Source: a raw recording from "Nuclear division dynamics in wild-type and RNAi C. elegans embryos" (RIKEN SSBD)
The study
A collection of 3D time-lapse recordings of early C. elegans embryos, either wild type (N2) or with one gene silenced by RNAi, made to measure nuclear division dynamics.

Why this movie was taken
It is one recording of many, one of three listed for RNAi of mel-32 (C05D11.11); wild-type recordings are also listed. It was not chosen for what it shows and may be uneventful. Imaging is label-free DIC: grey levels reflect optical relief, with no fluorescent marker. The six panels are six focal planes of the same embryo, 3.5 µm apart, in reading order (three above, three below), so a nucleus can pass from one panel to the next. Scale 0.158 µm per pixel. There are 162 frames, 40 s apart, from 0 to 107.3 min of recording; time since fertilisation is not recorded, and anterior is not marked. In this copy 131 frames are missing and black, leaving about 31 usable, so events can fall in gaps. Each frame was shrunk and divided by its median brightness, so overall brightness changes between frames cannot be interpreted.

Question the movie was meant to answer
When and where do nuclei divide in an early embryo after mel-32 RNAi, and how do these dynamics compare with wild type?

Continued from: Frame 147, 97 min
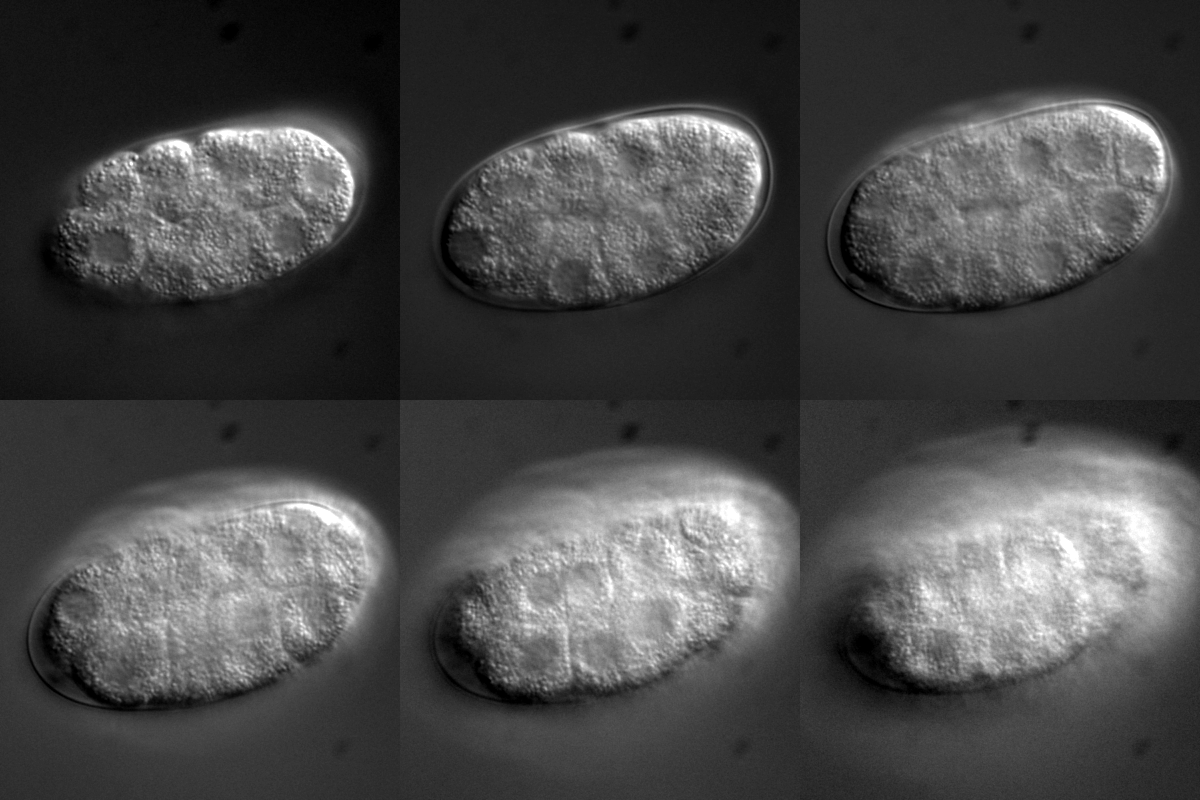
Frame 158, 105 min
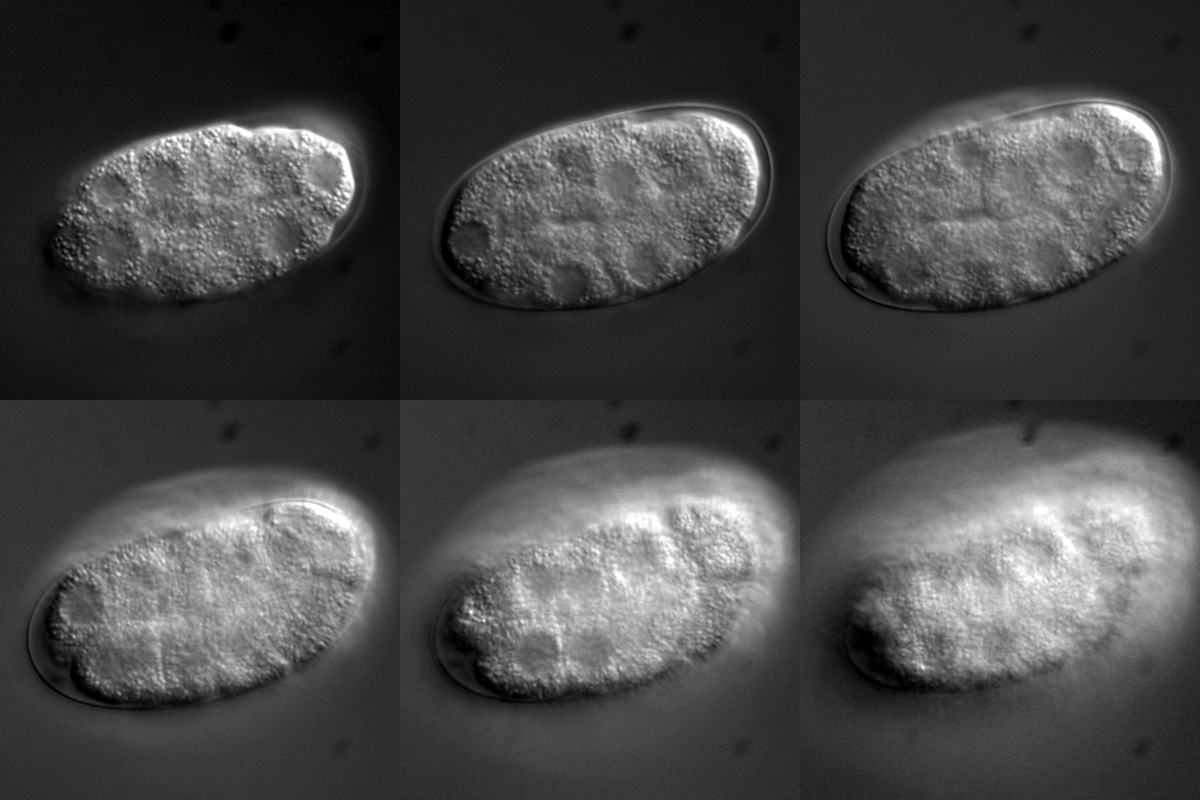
An E daughter is probably ingressing while the other ventral cells relax after their last divisions and most visible AB descendants wait for their next mitosis. One round, undivided nucleus now lies about 11 µm inside the ventral surface near a deeper boundary. A nucleus at nearly the same point along the axis was about 9 µm deep at 97 min. It stayed intact while its MS-like neighbours divided, as expected for an E daughter, whose cycle lengthens before it internalises. I cannot prove continuity across the seven-minute gap, and no gut marker reports its fate.

In the first plane, the domed cells and clefts of 97 min have given way to a nearly smooth ventral contour with several nuclei beneath it. Rounded cells re-adhering after cytokinesis fit this and support the earlier inference of MS-lineage division. In other work, neighbouring cells extend over the ingressing E daughters and seal the surface (PMC3583717), but such extensions cannot be resolved here.

Nuclei at the anterior tip and dorsally stay intact in the second plane, about 21 minutes after the last AB mitotic entry, and the close pair in the fifth plane still shows two yolk-poor discs. A posterior cell stands out as rounder behind a cleft; division or repacking is possible. I see no arrest after mel-32 RNAi.

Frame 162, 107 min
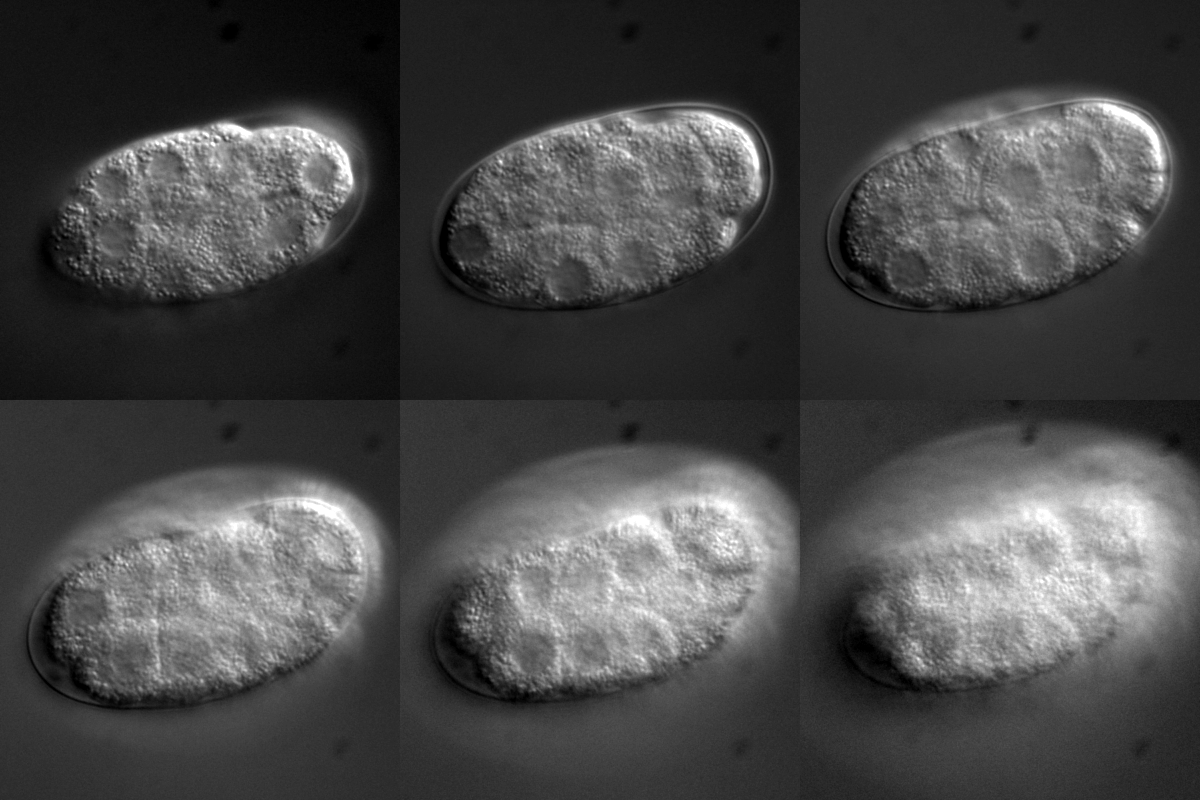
Most AB descendants remain in interphase as recording ends. Round nuclei persist at the anterior tip and dorsally, at sizes much like those at 105 min, and the deep pair in the fifth plane still shows two round, yolk-poor discs. The current AB cycle has therefore lasted at least 23 minutes, against about 20 before. A dense wild-type recording of the same collection takes about 24–25 minutes for this cycle, so its length here cannot yet be called abnormal.

By 106 min a sharp cleft opens at the posterior-dorsal surface through the first three planes, and it persists at 107 min. Posterior cells, perhaps C or P3 descendants, are probably rounding or separating there, but I see no division.

The interior nucleus lies about 12 µm from the ventral surface and has come into sharper focus about one plane deeper while the anterior-tip nucleus stayed put, so this is probably real movement. It has still not divided. This continues the inward course expected of an ingressing E daughter, although its identity remains unproven.

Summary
Rapid, maternally supplied divisions split the C. elegans zygote into lineages with different clocks, while polarity and contact signals set division planes and the shell confines packing. The zygote made a pseudocleavage furrow (0–3 min), entered first mitosis by 14 min, and had divided unequally into AB and P1 by 20 min. Both nuclei were still intact at 25 min; four cells were present by 40 min and repacked until 44 min. ABa and very probably ABp divided by 48 min. EMS was in mitosis by 50–51 min and furrowed across the long axis by 53 min; P2 probably entered mitosis near 55 min. The AB granddaughters lost their nuclei at 61–63 min after rearranging between left and right, and MS had probably divided by about 74 min. Eight AB descendants entered mitosis at 83–84 min and rebuilt nuclei by 87 min. The probable MS daughters divided between 91 and 97 min. By 107 min the embryo held perhaps 24–28 cells, most AB descendants were in interphase, and one undivided nucleus had sunk from about 6 to 12 µm below the ventral surface.

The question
The movie answers this partly. It gives usable times and places for the AB-daughter, EMS and P2 divisions (44–61 min) and for the AB mitotic entries near 62 and 83 min. The order of AB cells, then EMS, then P2 matches wild type, and nothing showed arrest or failed cytokinesis. Against three wild-type recordings of the collection, two AB cycles run long: about 17 against 14–16 minutes, then about 20 (18–23) against 16–17.5 minutes. The next, unfinished at 23 minutes, is not demonstrably long. Mitosis itself took only three to six minutes, so the extra time is in interphase. A second mel-32 embryo from the same date was slower still, about 22–27 minutes for the second of these cycles, whereas one from another date kept roughly wild-type pace up to the AB granddaughters. The slowing could therefore be mel-32 depletion or a cooler session; temperature and knockdown were not reported. The AB–P1 lag (25–40 min), AB furrows (63–74 min) and MS-lineage divisions (91–97 min) fell in gaps. Late lethality remains possible, since recording stops early.

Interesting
1. The AB cycles were long although mitosis was brief. In other work, replication stress delays early embryonic cycles through ATL-1 and CHK-1, more in P1 than in AB (PMC5058509), so mild nucleotide shortage could act here. Moderately sure of the length; unsure of the cause. Test: wild type and mel-32 RNAi side by side at one temperature with a histone marker, with and without chk-1 RNAi or thymidine, comparing AB–P1 lags.

2. The deep ABp daughter moved about 6 µm anteriorly and the shallow one about 4 µm posteriorly (55–61 min), while the ABa daughters turned mainly dorsoventrally. Chiral cortical flow skews these divisions in other work (PMC7394549) and may have started this rearrangement. Confident of the movement, less of its cause and handedness. Test: confirm image orientation, then image labelled myosin and membranes.

3. A ventral nucleus seen from 80 min stayed undivided while its AB and MS neighbours divided, and lay about 12 µm deep by 107 min. It probably belongs to an ingressing E daughter, the event that starts gastrulation at the 26-cell stage (PMC3583717); moderate confidence, with gaps in the track. Test: trace the lineage with an end-3 reporter and a membrane marker, and record longer.

